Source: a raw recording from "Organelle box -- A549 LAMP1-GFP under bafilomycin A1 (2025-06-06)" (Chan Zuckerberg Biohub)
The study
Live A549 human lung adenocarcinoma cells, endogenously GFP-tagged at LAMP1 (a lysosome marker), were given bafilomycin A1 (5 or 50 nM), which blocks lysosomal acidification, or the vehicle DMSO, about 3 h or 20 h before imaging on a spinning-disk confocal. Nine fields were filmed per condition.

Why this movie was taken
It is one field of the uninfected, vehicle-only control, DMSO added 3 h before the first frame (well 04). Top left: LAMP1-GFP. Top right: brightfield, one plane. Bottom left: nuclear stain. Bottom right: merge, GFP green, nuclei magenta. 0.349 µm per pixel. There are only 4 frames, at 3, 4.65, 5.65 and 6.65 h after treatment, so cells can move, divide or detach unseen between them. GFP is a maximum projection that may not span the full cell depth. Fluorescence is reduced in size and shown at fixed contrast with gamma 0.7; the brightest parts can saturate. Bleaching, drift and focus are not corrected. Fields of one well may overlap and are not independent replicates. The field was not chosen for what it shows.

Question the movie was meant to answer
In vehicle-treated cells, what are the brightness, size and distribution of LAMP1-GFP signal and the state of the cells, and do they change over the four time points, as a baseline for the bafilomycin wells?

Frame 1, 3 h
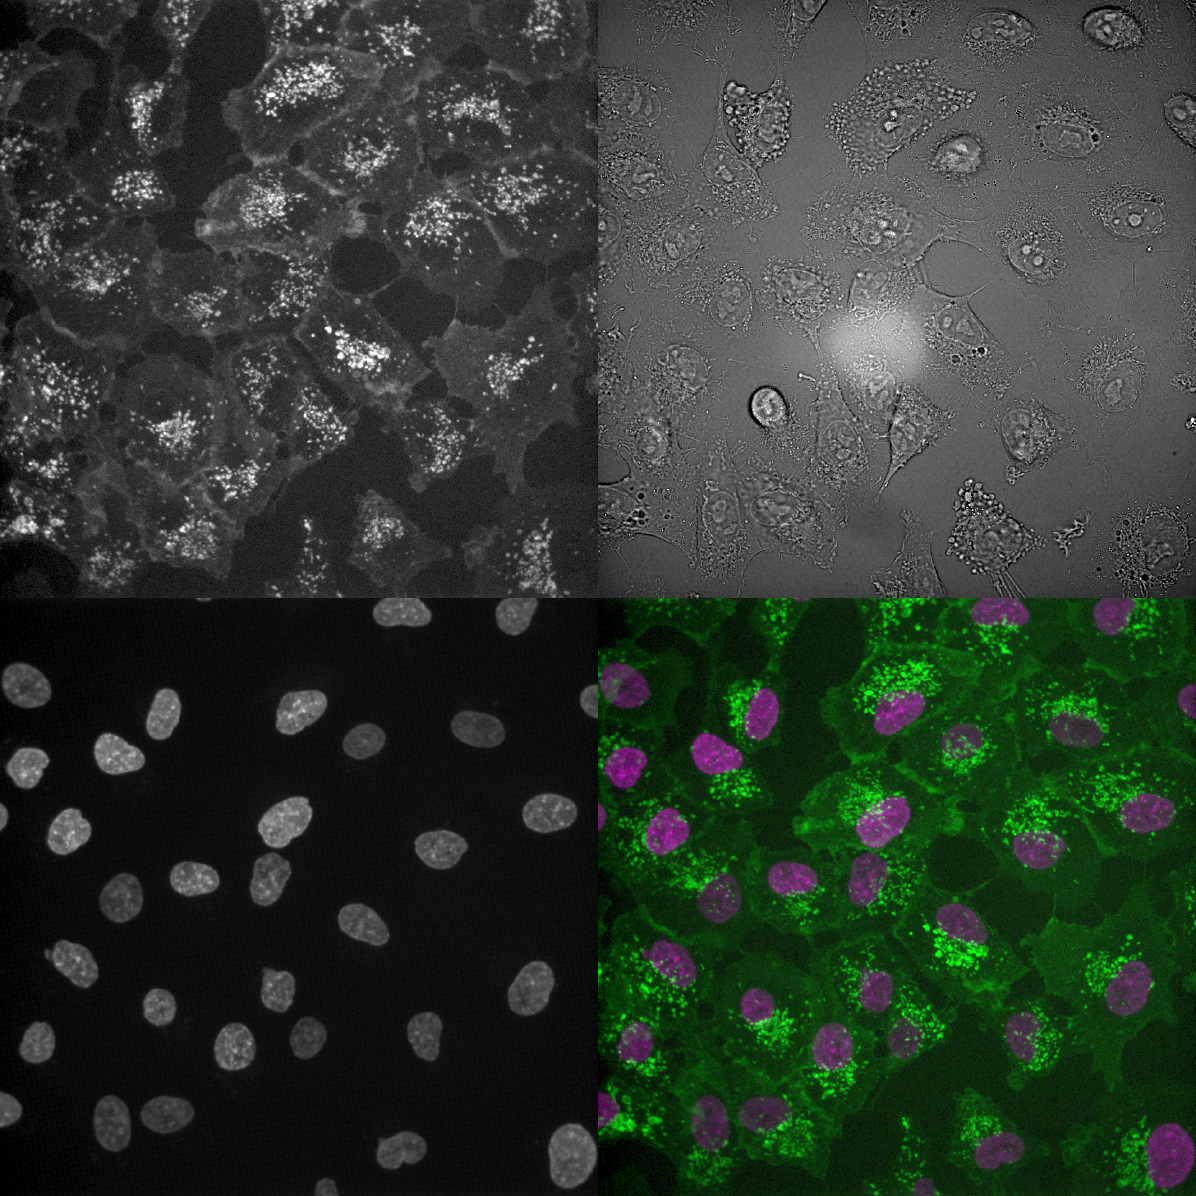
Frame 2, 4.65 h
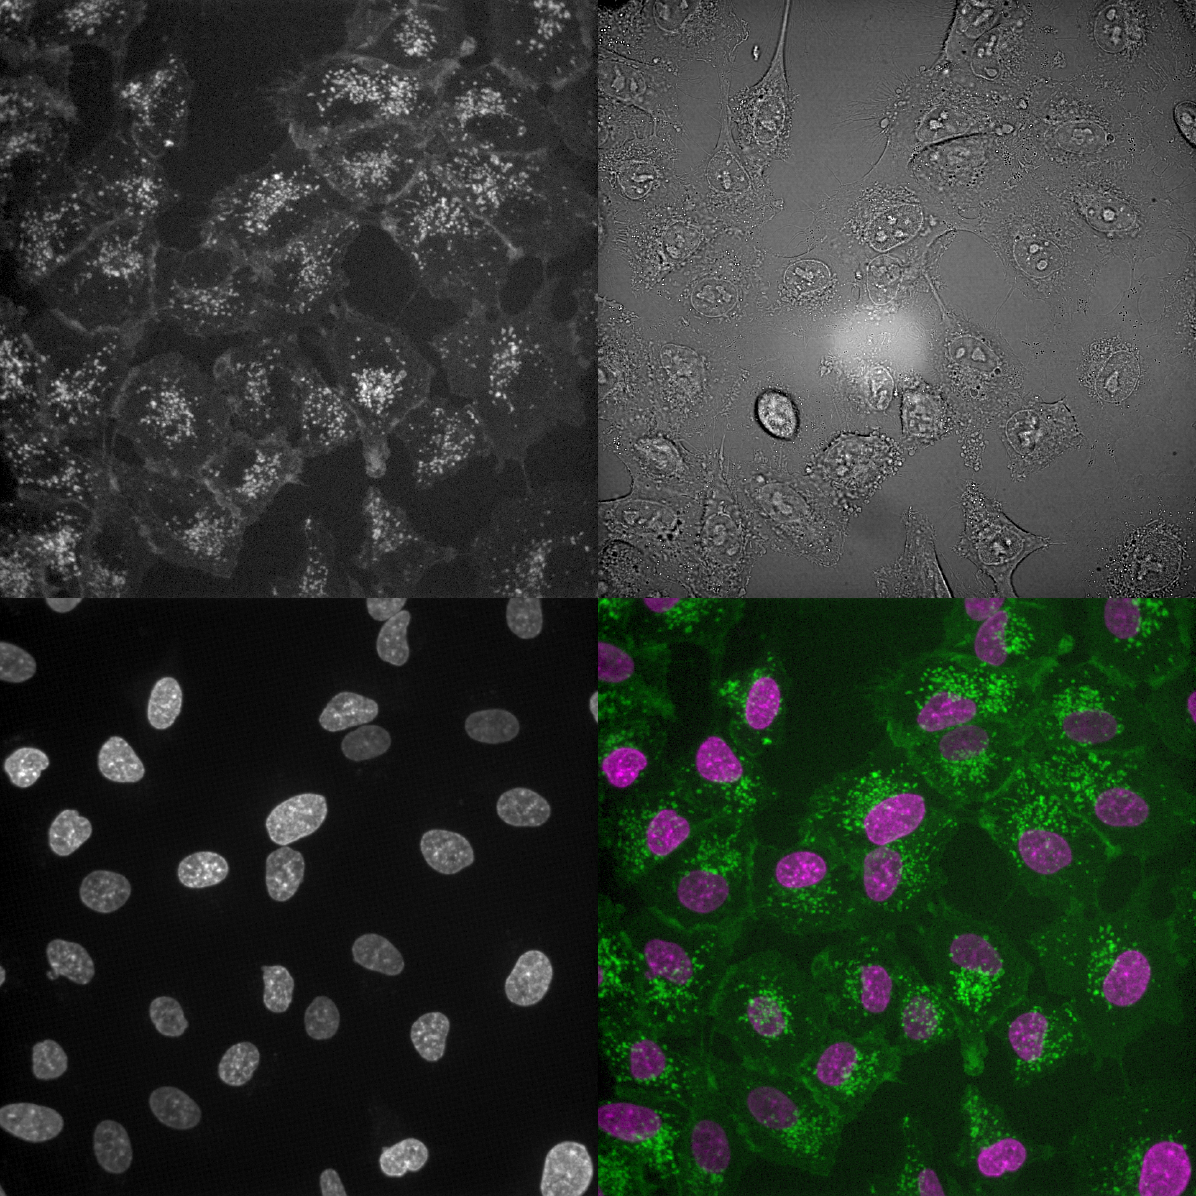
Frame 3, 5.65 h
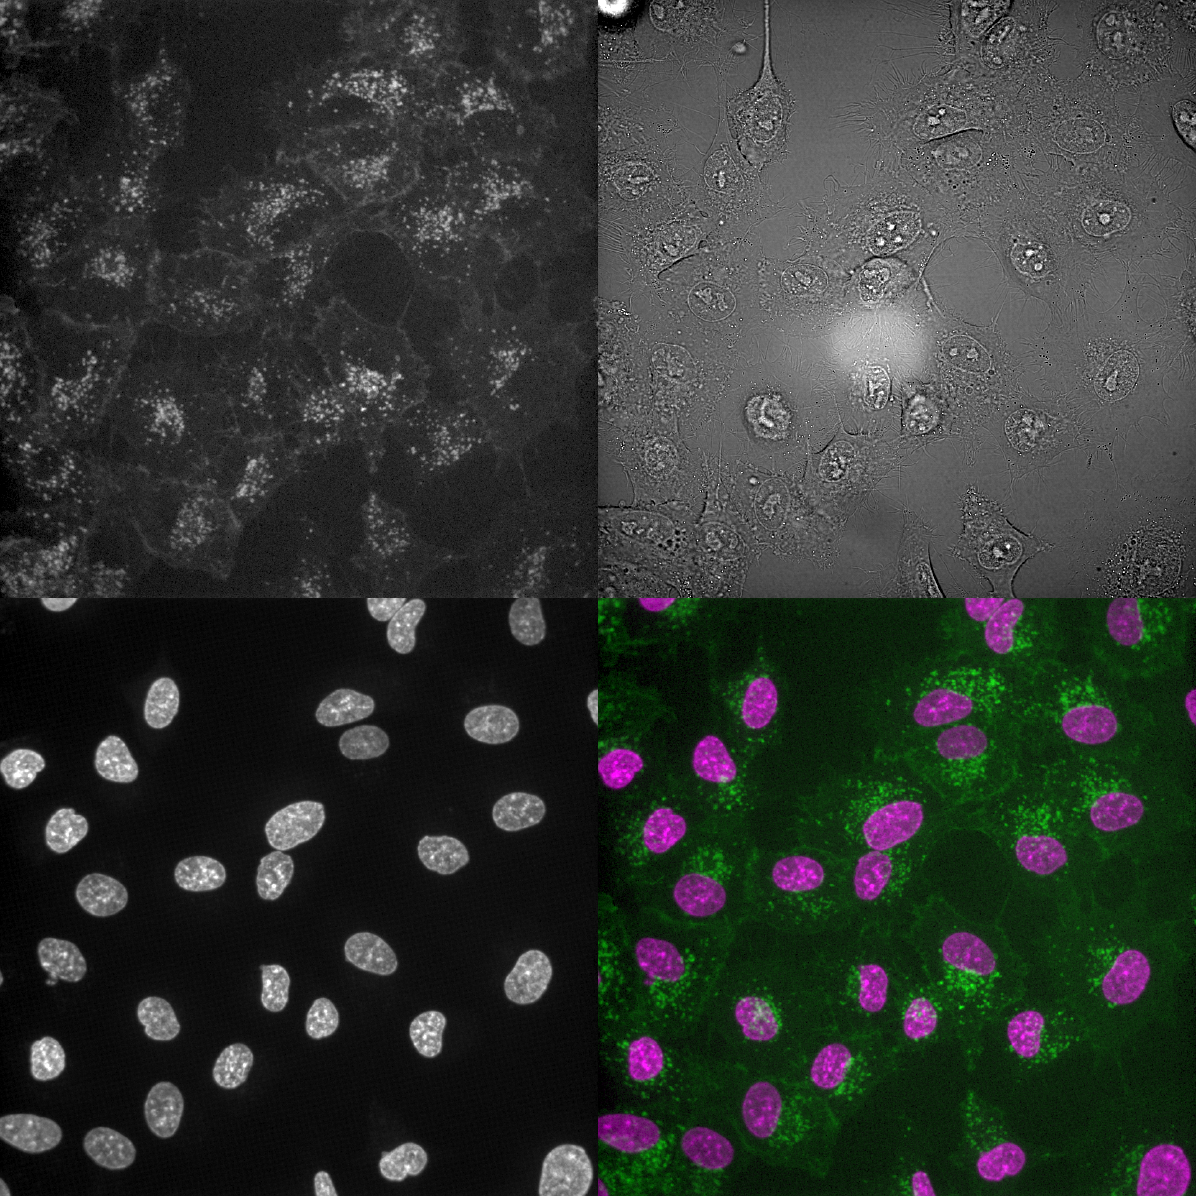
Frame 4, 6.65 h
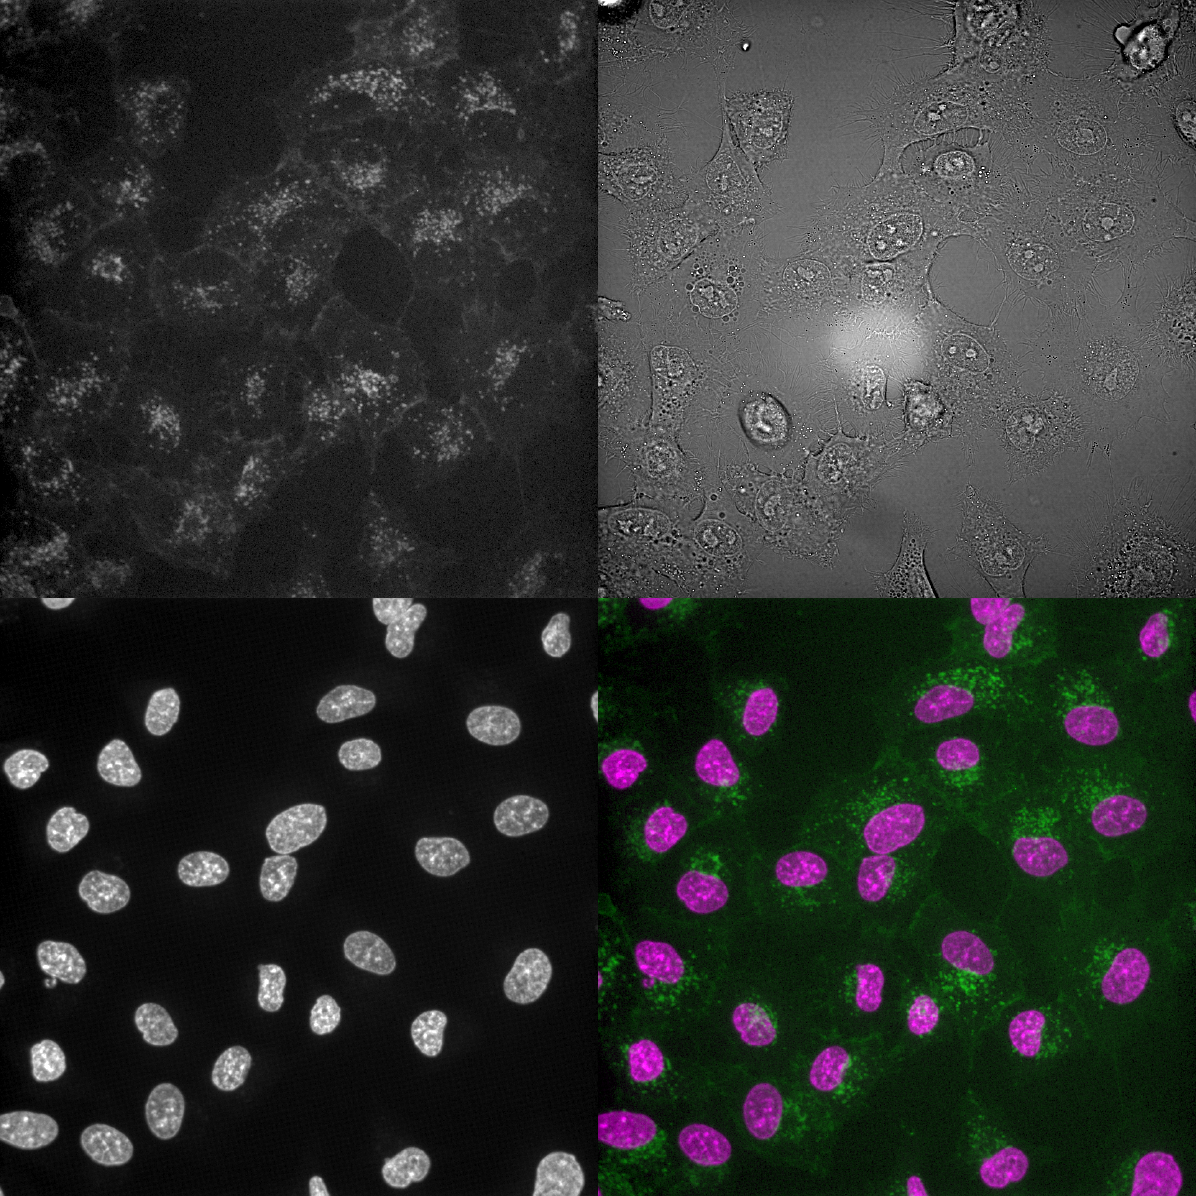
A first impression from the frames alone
A chromatin bud moves around its nucleus, then sits on a stalk and looks ring-like. Frames: a small bump lies at the upper-left end of the nucleus at 3 h and on its lower-left flank at 4.65 h. At 5.65 and 6.65 h it stands out below on a thin stalk, and at 6.65 h its rim looks brighter than its centre. Nuclear buds are known in cancer lines and can hold chromatin that herniated through a weak lamina or trails on a bridge. Inference: the bud travelled with a rotating nucleus, or moved along the rim, and then became constrained to a stalk without a visible mitosis. A micronucleus forming by interphase budding would be more unusual than one left by a mitotic error. With four frames, one bud replacing another is not excluded.

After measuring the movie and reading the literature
Micronucleus-like body slides around a nearly still nucleus
In one untreated-control cancer cell, a small DNA-stained body appeared to move about 70 degrees along the edge of its nucleus over 2.65 hours while the nucleus turned only about 12 degrees, and it stayed near the edge of the cell's lysosome cloud, which swung the same way; why it moved was not tested.

The missing tests come first. Nothing here proves that it is one body throughout, that it is separate from the nucleus, or what moves it: there are four frames, no lamin or microtubule marker and no z-stack. The test for a special link to the lysosomes did not support one.

What is seen is a small DNA-stained body, about 4 µm wide, against the nucleus of one vehicle-treated A549 cell in all four frames. The first reader asked whether it rode on a rotating nucleus or moved along the rim. Chromatin foci answer this. They register at 0.81-0.94, against 0.33-0.38 for rival angles, and show the nucleus turning only 12 degrees. The body shifted 81 degrees, so about 68 degrees, a chord of about 10.6 µm, is relative to chromatin. A second segmentation gives 49 degrees, then 24, then 3 back. Three bodies in other movies stayed within 3 degrees in all four well-registered steps. So 1 of 4 bodies slid, and the controls sit on less regular nuclei.

The cause is inference. The LAMP1 cloud swung the same way in all 72 analysis settings, median 72 degrees, and matched the body step by step in 48. Against that, the pipeline used for other cells gives this cell's cloud 121 degrees, with no step-by-step match. There, 4 of 51 other cells swung at least 60 degrees in that sense and 3 of 51 ended as near the body's total as 20 degrees. A micronucleus carried by cytoplasm as the cell re-polarises therefore remains a hypothesis. Replacement of one bud by another, a leaning tethered bud, and a body at another depth all survive.

Two parts of the original description weaken. The pale centre is already there at 4.65 h, so the ring is not late. The stalk is unresolved: the nuclear edge blurs over about 0.9 µm, and the junction reads 36-45% at 5.65 h and up to 67% at 6.65 h. Projection could give the contact, stalk and ring, but not the in-plane shift. Peak stain equals the nucleus, while area-averaged stain is about half, so a bleb is not excluded by brightness. The body is present from frame 1, so its origin cannot be read.

There is no source paper and the record does not mention it. The nearest paper opened, PMC3206950, films stalked interphase buds forming with cell blebs; it is about formation, not sliding. The passages read on micronucleus fate report no such movement. What is left as new is one case of apparent sliding around a nearly still nucleus, absent from a limited search. Frequent 3D imaging with lamin and microtubule markers would settle it.

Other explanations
1. Bud carried by a rotating nucleus: rejected as main cause; rotation supplies 12 of about 80 degrees. The method detects turns up to 60 degrees in other nuclei.

2. One bud withdrawn and another formed elsewhere (about 15%): not excluded. Against: one body per frame, similar size and hollow texture, successive positions in one direction. For: the largest jump (22.8 px) falls in the longest gap.

3. Tethered bud or herniation whose neck shifted or leaned (about 15%). For: bulge and junction, area-averaged stain about half the nucleus, as PMC11883270 reports for blebs. Against: peak stain equals the nucleus; the average is lowered by blur and the hollow centre; a neck moving about 10 µm through chromatin-bound lamina is hard to picture (inference).

4. Projection: a body above or below the nucleus, or DNA of another cell, displaced in depth (about 10%). Projection could create the apparent contact, the stalk and the ring. It could not create the in-plane shift of the body relative to chromatin, but a body at another height could shift without sliding along the rim. Whether the nuclear panel is a projection is not stated. A LAMP1 border to the left neighbour runs near the body in frame 4.

5. Drift, bleaching, saturation, averaging: drift is removed by registration; body pixels reach at most 0.65 of full scale; no averaging over time or cells produced the shift. Reduced image size and blur limit the stalk and ring readings.

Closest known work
NEAREST: PMC3206950 (opened at search terms): live COLO 320DM cells form stalked, lamin B1-negative nuclear buds in interphase together with large cytoplasmic blebs. Same: small chromatin body beside an interphase nucleus, possibly stalked. Differs: formation in weakly attached, double-minute-bearing cells; here the body exists from frame 1 and no formation was seen. Left as new: the shift along a registered, nearly still nucleus, in one cell, and the parallel lysosome swing.

PMC7502055 (opened at search terms): 10-min imaging of etoposide-induced HeLa micronuclei for 96 h; most persist, a minority reincorporate. Same: persistence. Passages read give no motion relative to the nucleus.

PMC9968706 and PMC10837050, both opened at search terms: micronucleus fate and cGAS; no motion result in passages found.

PMC8080619 (review, opened at search terms): micronucleus origin and rupture; no such motion found.

PMC11883270 (opened at search terms): nuclear blebs have about half the DNA density; peak stain here differs, area-averaged stain does not clearly.

PMC13582872 (opened at search terms): gamma-tubulin in and near micronuclei; a lead to a cytoskeletal link, not motion.

PMC12058119 (not opened): Golgi reorientation in migrating cells; relevant to organelle swing only.

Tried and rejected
Nuclear rotation as the cause: rejected. Late ring: rejected, hollow from 4.65 h. Growth from stain gain: rejected as a segmentation effect. Resolving the stalk from valley depth: failed, blur too large. Brightfield localisation: failed, offset to fluorescence. Chance test for lysosome co-movement over 51 other cells in six movies: did not support a special match. Coupling of cloud and nuclear rotation: r=0.10 over 94 polarised steps in main, other7 and other5, with repeated cells. First-step base rate: 10% of 20 cloud swings were 45 degrees or more in this sense. Later other10 steps: registration failed, not counted. The automated detector mostly returned edge-cut nuclei as 'detached' objects, so no rate per condition is claimed and vehicle was not compared with drug.

